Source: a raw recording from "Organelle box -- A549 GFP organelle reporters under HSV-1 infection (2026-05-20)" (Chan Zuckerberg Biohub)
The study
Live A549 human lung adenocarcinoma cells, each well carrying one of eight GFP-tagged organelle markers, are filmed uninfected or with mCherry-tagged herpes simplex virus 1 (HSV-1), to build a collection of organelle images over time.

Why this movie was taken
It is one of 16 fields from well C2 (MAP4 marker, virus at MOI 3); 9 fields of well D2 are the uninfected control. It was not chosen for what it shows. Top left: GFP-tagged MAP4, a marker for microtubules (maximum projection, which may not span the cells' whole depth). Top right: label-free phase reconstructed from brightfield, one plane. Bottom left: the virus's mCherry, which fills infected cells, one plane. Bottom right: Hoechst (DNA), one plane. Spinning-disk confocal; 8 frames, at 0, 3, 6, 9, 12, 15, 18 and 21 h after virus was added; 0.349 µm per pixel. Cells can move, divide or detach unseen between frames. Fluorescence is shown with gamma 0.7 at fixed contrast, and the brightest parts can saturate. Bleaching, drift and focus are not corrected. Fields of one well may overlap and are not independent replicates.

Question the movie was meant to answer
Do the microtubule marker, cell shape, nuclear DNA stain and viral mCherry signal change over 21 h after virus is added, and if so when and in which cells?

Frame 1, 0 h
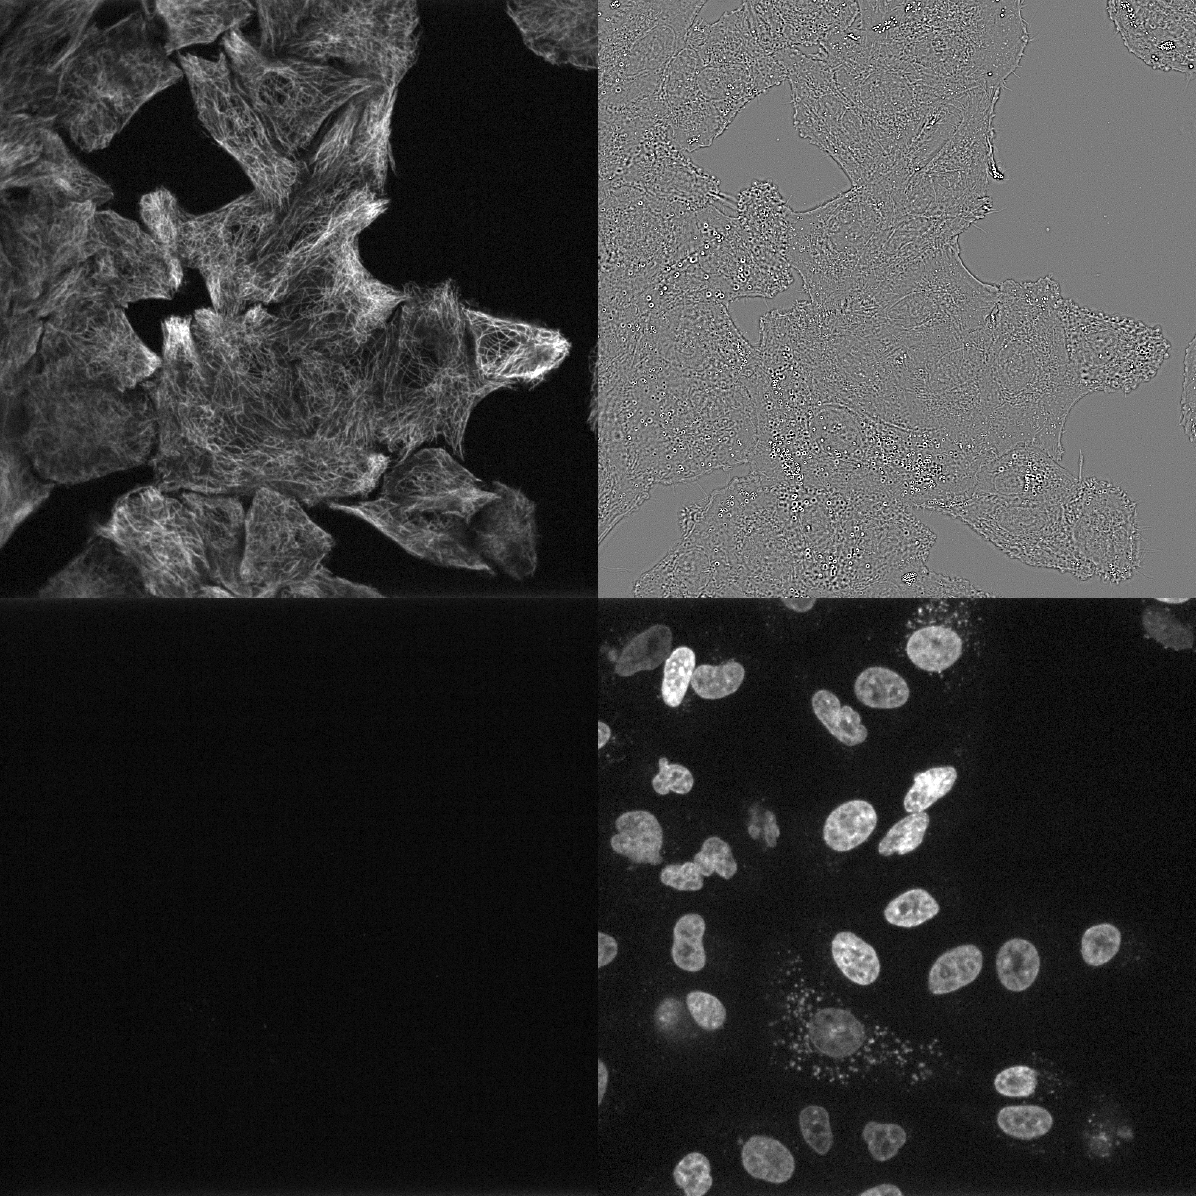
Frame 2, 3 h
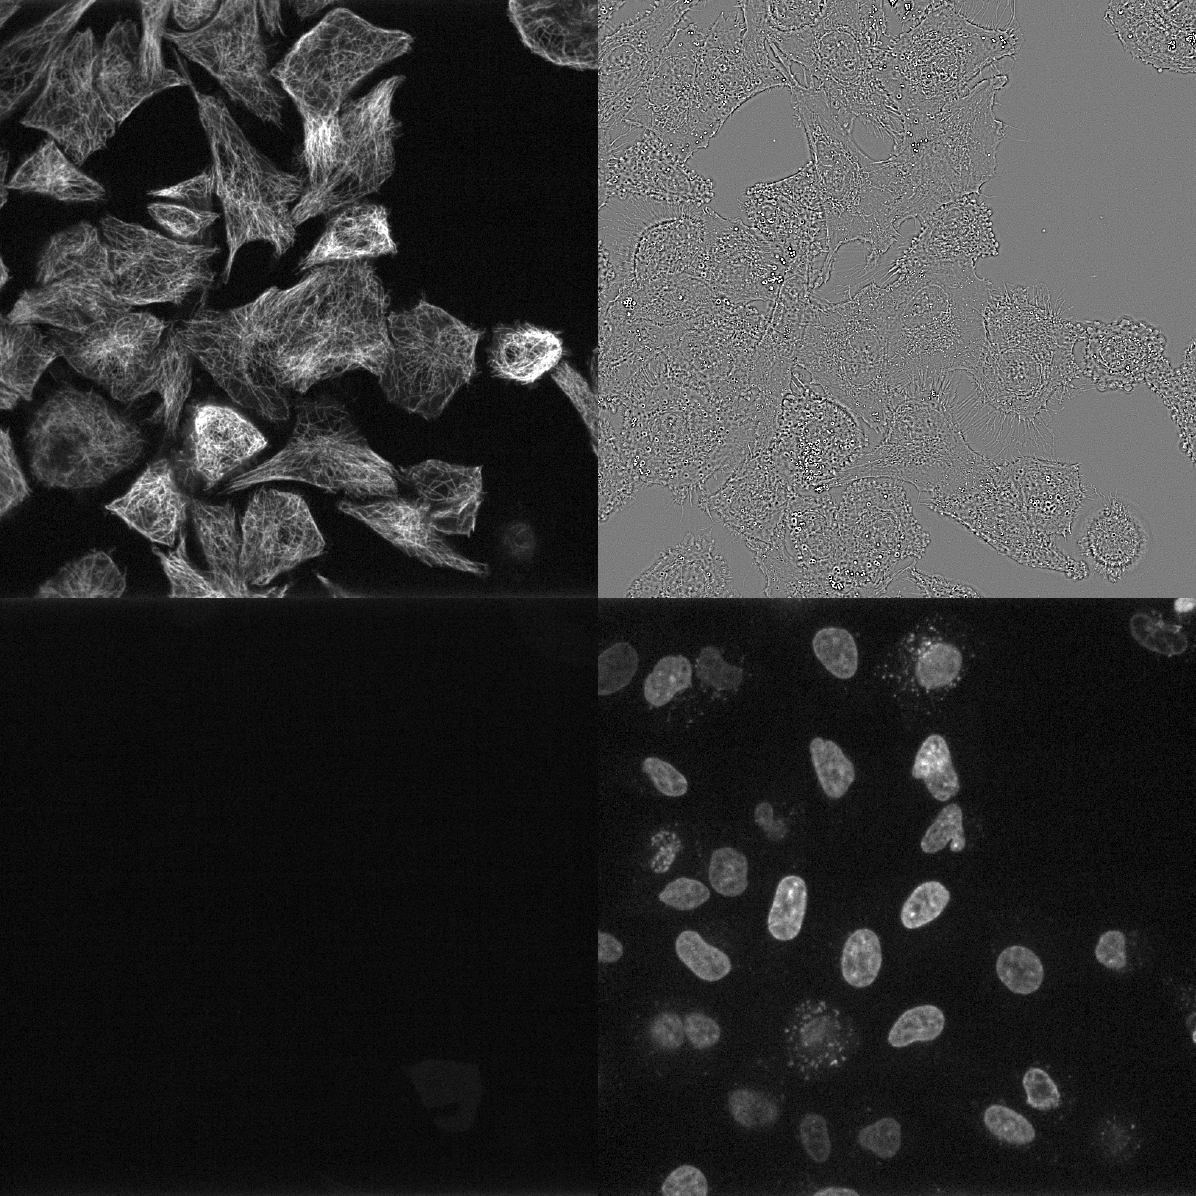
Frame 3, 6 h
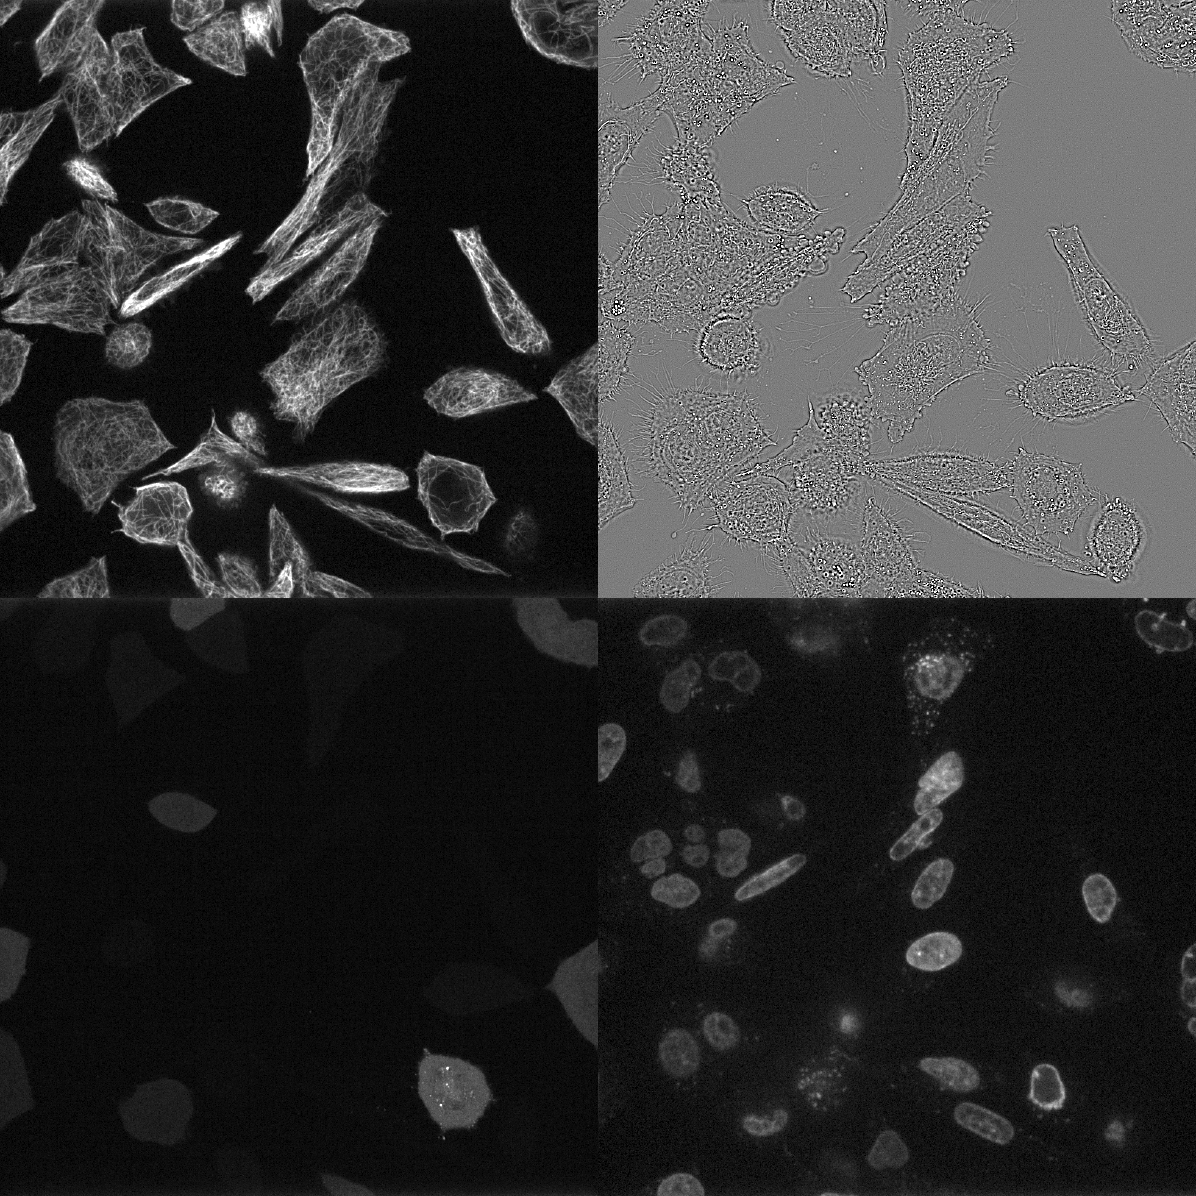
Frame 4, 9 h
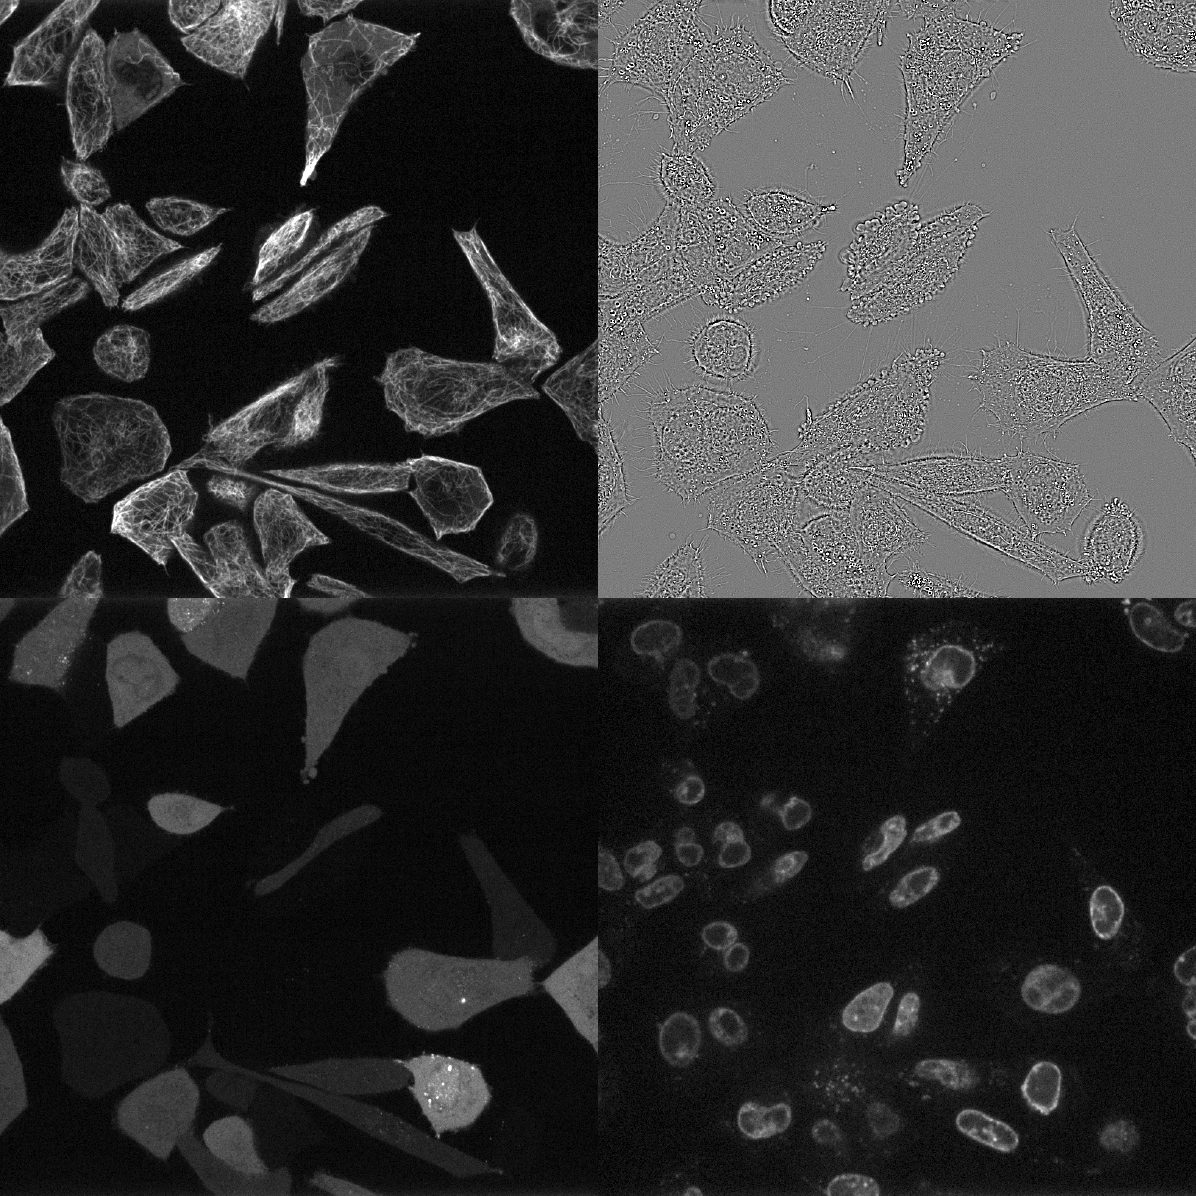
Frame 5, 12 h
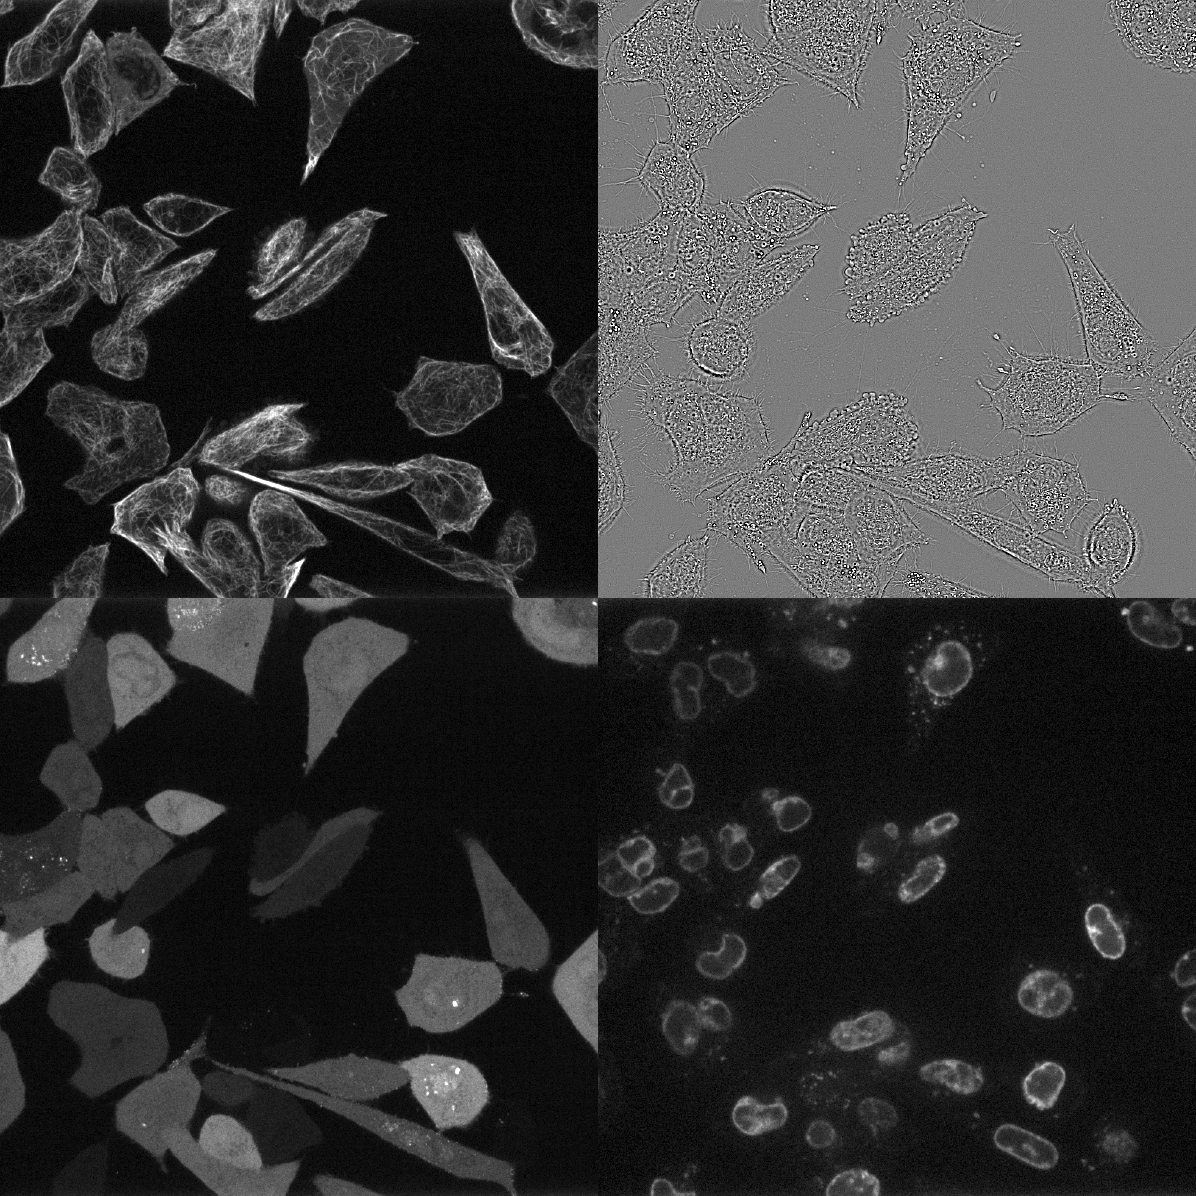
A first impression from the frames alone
Sheet-wide contraction and cell separation precede viral reporter expression. Seen: by 3 h a nearly closed sheet has drawn apart, and by 6 h it is separate spindles and compact cells. At 3 h only one cell is clearly mCherry-positive, so the shape change leads the reporter in almost every cell. Per the notes, two other infected fields did the same and the uninfected fields did not. Known: incoming tegument proteins and immediate-early genes act within hours, and HSV can disturb adhesions. Inference: the near-synchronous response across cells that later differ widely in reporter onset suits a shared trigger (entry, virion components, an inoculum factor, or loss of neighbour tension) better than late viral protein in each cell. Only one control well exists, so handling remains possible.

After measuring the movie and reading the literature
Infected cell sheet retracts; lead over reporter unproven
In three filmed fields of one well given herpes virus, the cell sheet pulled apart within 3 to 6 hours while three fields of one untreated well closed their gaps, but the movies cannot show that most single cells shrank before their own infection began.

What is not established comes first. No mock inoculum, UV-inactivated virus, dense sampling or immediate-early marker exists here, and there is one well per condition. Cause and mechanism are untested. The per-cell test that the claim needs was run and was weak: of 42 tracked cells mCherry-negative at 3 h, 15 had lost a fifth of their area, against 34 of 181 control pairs over a 3 h step. Only one field of three, C2_12 (7 of 12), is clearly above that floor.

What is seen is a field-level change. In 3 of 3 infected fields GFP-MAP4 cover falls over 0, 3 and 6 h: 69, 56, 42%; 53, 38, 32%; 54, 50, 42%. Only 3 of 79 nuclei are clearly mCherry-positive at 3 h. In 3 of 3 uninfected fields the gaps narrow, although their GFP is often out of focus early and the phase mask used for them barely registers retraction in infected fields.

The phase panel shows how cells part. Vacated ground in the main field is crossed by straight threads from withdrawn edges, while old gaps are smooth. These look like retraction fibres, so I infer cells drawing in while held at old attachments. Microtubules are still dense and sharp in most cells. The maximum projection may lose thin edges and exaggerate the area loss, but the phase gaps are independent of it.

By 6 h, 29 of 45 tracked infected cells had shrunk, against 9 of 35 control cells, of which 8 came from the badly focused D2_2. Among cells still negative at 6 h, 8 of 9 had shrunk in two fields but 1 of 6 in the third. Median cell area had not fallen by 3 h in the main field or C2_9. 'Nearly closed', 'almost every cell' and 'near-synchronous' should be dropped.

Reporter lag is the simplest explanation of the lead. Hoechst fell 40-57% by 3 h in infected fields and a few nuclei had rim DNA, though two control fields dipped too and recovered, and median nuclear texture hardly moved. ICP0 fluorescence appears at 2-3 h in a timestamp virus, and mCherry onset can spread over more than 3 h.

Rounding and contact breakage are known HSV-1 effects; contractile activity rises in another cell type. The nearest paper opened places rounding later. What remains is a timing detail: early field-level retraction in A549, in one well.

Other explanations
1. Handling or inoculum medium (serum, cell-derived factors, dye differences between wells). FOR: one well each, no mock inoculum described; Hoechst dims across the infected well early; C2_12 shrinks in 7 of 12 cells still negative at 3 h. AGAINST: no re-spreading in 21 h, which persistent infection equally explains. About 0.23.
2. Shared non-cell-autonomous trigger (virion binding at junctions, loss of neighbour tension), the first reader's preference. FOR: 8 of 9 cells negative at 6 h in main and C2_12 had shrunk. AGAINST: 1 of 6 in C2_9; timing differs between fields; nearly all cells become positive by 9-12 h, so negative means later, not uninfected. About 0.12.
3. Projection, focus, threshold or display. The GFP maximum projection may not span the cells and drops dim thin edges, so area loss can be exaggerated; gamma and scaling are fixed. AGAINST as full cause: microtubules are sharp at all three times and the gaps with threads appear independently in single-plane phase. About 0.03 as full cause.
4. Detachment or migration. Counts mostly stable, threads mark former edges; a few lost cells not excluded. About 0.02.

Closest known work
NEAREST: PMC7948757 (opened): HSV-1 ICP0/gC timestamp virus in live cells. ICP0 fluorescence appears at 2-3 hpi; cells usually start to round at stage 3, with gC-mCherry. Same: shape change tied to infection, wide cell-to-cell variation. Differs: fibroblasts, later rounding. What is left as new is only an earlier, field-level retraction with threads in A549, at 3-6 h, in one well.
PMC6249643 (opened): HSV-1-GFP in HeLa, cytopathic effect from 8-10 h, no HSV time point between 0 and 8 h; early contraction is described for vaccinia.
PMC5671993 (opened): HSV-1 mCherry onset differs by more than 3 h among cells; explains scattered reporter onset; no cell shape in the passages read.
PMC8500954 (opened): HSV-1 raises active RhoA, stress fibres and contractile activity in trabecular meshwork cells, Rho-kinase inhibitor sensitive. Differs: cell type, no reporter timing.
PMC10385634 (opened): ICP4-linked Rap1b activation and cytoskeletal rearrangement from early infection in corneal epithelial cells; no sheet separation in the passages read.
PMC10317221 (opened): rounding and breakage of cell contacts are standard HSV-1 cytopathic effect, attributed to late proteins in fibroblasts.
PMC2882321 (opened): ICP0 dismantles microtubules; here they are still dense in most cells at 3 h.
PMC5676043 (opened): H1299 lung line, cell state predicts viral expression; no early contraction in the passages read.

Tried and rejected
Per-cell lead over reporter: came out weak; 15 of 42 at 3 h, with 34 of 181 control pairs as false-positive floor. Repeating with an Otsu mask gave 15 of 43 in infected cells, but in D2_8 it called 33 of 78 pairs shrunk because a confluent sheet has no background mode, so Otsu is not used for that control. Area-mCherry correlations: sign differs between fields, small n, uncorrected. Fixed GFP threshold on early controls: invalid where GFP is out of focus. Coarse phase mask: blind to infected retraction because threads and halo count as occupied. Isolated-component test: too few single cells. Nuclear rim/core and CV at 3 h: medians barely moved. Single-plane mCherry with unknown promoter: absence at 3 h is not absence of viral expression.

